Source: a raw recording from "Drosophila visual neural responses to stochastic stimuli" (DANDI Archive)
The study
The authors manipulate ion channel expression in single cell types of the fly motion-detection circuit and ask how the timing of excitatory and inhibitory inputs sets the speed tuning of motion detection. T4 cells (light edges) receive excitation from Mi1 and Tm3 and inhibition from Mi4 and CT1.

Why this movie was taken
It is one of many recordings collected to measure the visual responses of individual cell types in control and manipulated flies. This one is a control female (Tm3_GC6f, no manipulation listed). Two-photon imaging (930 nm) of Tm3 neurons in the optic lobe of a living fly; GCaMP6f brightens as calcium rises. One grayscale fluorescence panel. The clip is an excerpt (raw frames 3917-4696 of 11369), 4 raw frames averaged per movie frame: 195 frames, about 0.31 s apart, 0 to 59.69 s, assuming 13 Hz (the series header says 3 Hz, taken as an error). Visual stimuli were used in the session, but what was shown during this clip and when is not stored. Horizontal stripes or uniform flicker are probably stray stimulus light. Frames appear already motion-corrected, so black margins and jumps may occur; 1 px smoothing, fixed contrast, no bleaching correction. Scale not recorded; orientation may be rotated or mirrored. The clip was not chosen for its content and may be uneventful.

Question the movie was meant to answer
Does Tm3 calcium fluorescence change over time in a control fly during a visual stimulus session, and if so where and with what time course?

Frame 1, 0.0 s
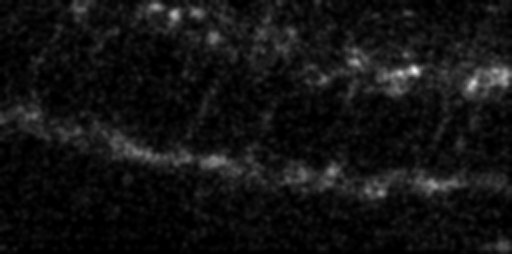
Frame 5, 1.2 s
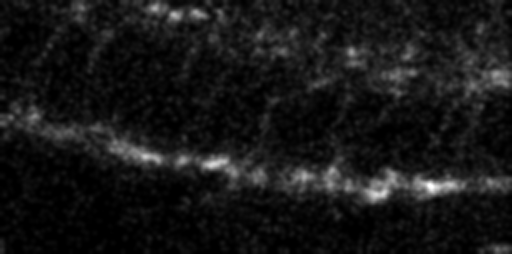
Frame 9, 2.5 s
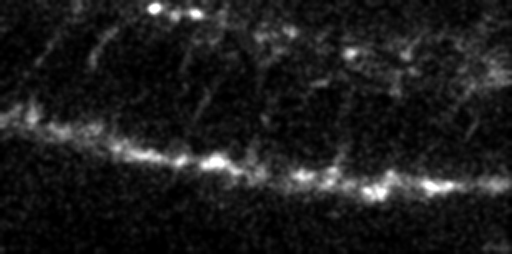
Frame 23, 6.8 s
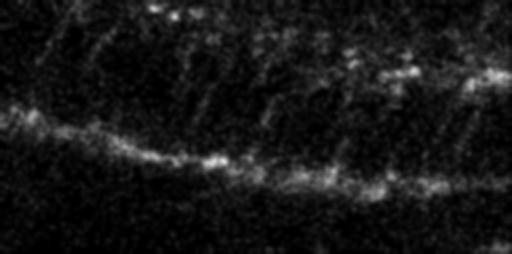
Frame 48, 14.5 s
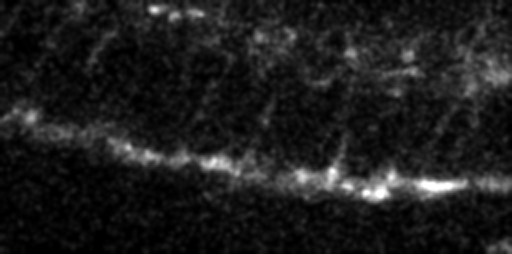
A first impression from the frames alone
Inner-margin arbors cycle in opposite phase to the Tm3 terminals, as an OFF-type compartment or cell would. Seen: these arbors are bright at 0, 8-10, 18-20, 28-30, 37-40, 47-49 and 57-60 s, when the terminals are dim, and weaken in each of the six high phases while roughly keeping their outline. Known: Tm3 is an ON cell, and L1 hyperpolarizes to light and arborizes at M1 and M5. Inference: Tm3 could have a compartment where calcium falls during ON drive. The driver could also label a few OFF-signed cells, and L1-like terminals at M5 would have the right sign and plausibly the right depth. A stimulus-locked focal change could also do it. Driver contamination or motion seems likelier than a new Tm3 property, but each would matter for reading pooled Tm3 traces.

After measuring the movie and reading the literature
Opposite-signed arbors in a Tm3 recording
In one control fly, a thin row of labelled branches in the outer visual layer dimmed in all six periods when the rest of the labelled cells lit up; this looks more like an opposite-signed signal than a focus change, but the tissue also moves slightly with each cycle, and which cell the branches belong to is unknown.

What cannot be tested comes first: there is no structural marker, depth stack, stimulus record or driver stain, so the cause of this effect is open.

In one control fly the terminals of the inner layer, and bright spots in the distal layer, rise and fall on a 10 s cycle, probably 5 s of stimulus and 5 s of interval (inferred). Along the inner margin of the distal layer a row of arbors does the reverse. Of six regions measured, five are dimmer in every one of six high phases than in any low phase, reversing at 11 of 11 phase changes; the sixth does so at 9 of 11. The first reader's observation holds, and the row extends further along the margin than described.

The serious rival is movement in depth. A sub-pixel vertical shift does follow the cycle, in the terminals, the distal spots and weakly in an unrelated corner object. It correlates with the arbors even after the terminal signal is removed, and removing the shift statistically leaves only about a quarter to a half of the effect. That counts against a pure calcium reading, although shift and phase are too entangled to separate. The in-plane shift itself is too small: moving the low image by 1-2 px predicts less than half of the change.

Two results favour a real signal. At the end of the high phase the two large arbors brighten before the terminals fall in 6 of 6 events each, and the mean jump happens while the shift is flat and the terminals are themselves briefly rising. In 11 frames everything is bright together and in 9 everything is dim (frames 118-119). A simple exchange of planes gives neither. Slow indicator decay could lengthen the falling-edge lead, but not produce the joint rise. At the start of the high phase the lead is mixed and the shift coincides.

Averaging four raw frames, the fixed contrast and the excerpt cannot invert one region against another. The source's own motion correction, and depth movement it cannot correct, could contribute.

None of five other movies shows the inversion, but only two cycle strongly enough to test it. Absence there favours a local cause, off-target cells or movement, over a general Tm3 property. L1 is a candidate because its GCaMP6f signal falls with light increments (PMC8967382), but that was measured in M1. 'OFF' is not shown.

The source paper could not be opened. Left as new is one fly in which a Tm3-labelled field contains opposite-signed arbors. In practice, pooling the right-hand distal layer nearly hides the response (1.11 whole, 1.54 outer, 0.86 inner).

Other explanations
1) Cycle-locked movement in depth, about 25%. For: a cycle-locked in-plane shift in several bands, including the corner object; shift-arbor correlations; coincident change at onset; one plane; effect in one fly. Against: the falling-edge jump without mean shift, the all-bright and all-dim frames, preserved pattern, and axons whose normalised sharpness is unchanged (0.023/0.022). Not excluded.

2) A Tm3 compartment with opposite sign, about 12%. For: the row follows the labelled layer just inside ON spots. Against: 0 of 2 fairly testable flies; no traced continuity.

3) Tm3 cells with receptive fields off the stimulated area or surround-inhibited, about 8%. Against: nearby distal spots and terminals are ON.

4) Lateral motion alone, bleaching, saturation, stray light, averaging or processing, about 5%. Against: predicted size too small; both signs in the same frame; six reversals.

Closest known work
Nearest, opened at passages: PMC8967382. L1 axon terminals in M1, GCaMP6f, respond negatively to light increments with transient and sustained parts. Same: sign, indicator, sustained plateau. Differs: L1 driver, layer M1, known stimulus. What is left as new is only that opposite-signed arbors occur inside a recording labelled Tm3, in one fly.

PMC13211874 (passages): C2/C3 in M1, M5, M8, M9 with 5 s ON / 5 s OFF flashes; ON increase with plateau, weaker proximally; no inversion in the passages read.

PMC6823504 (passages): L1 responds to decrements, Mi1 is ON; sign logic only.

PMC5435463 (passages): Tm3 and Mi1 as main T4 inputs; no such compartment in the passages read.

PMC7485980 (passages): L1/L2 physiology; nothing on this.

PMC6079023 (abstract only): calcium falls in Mi1 M8-10 when L1 is driven.

Yang et al. 2016 Cell, cited in a check, was not found or read and may hold relevant layer-resolved data.

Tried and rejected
Lateral swap: best high/low alignment is 0-1 px over a ±20 x ±12 px search. Circular-shift null is uninformative because of the 10 s rhythm. Regressing out the shift removes about half to three quarters of the effect, but shift and phase are collinear. Within-phase arbor-terminal correlation is near zero (0.11, 0.14), neither supporting nor excluding coupling. Negative local-contrast patches in rec_15982755 are weaker ON responses, not inversion. The corner object is not a clean marker: ratio 1.13 and it drifts. My earlier general lead of 0.9 s is narrowed: it holds at falling edges, not reliably at rising edges.

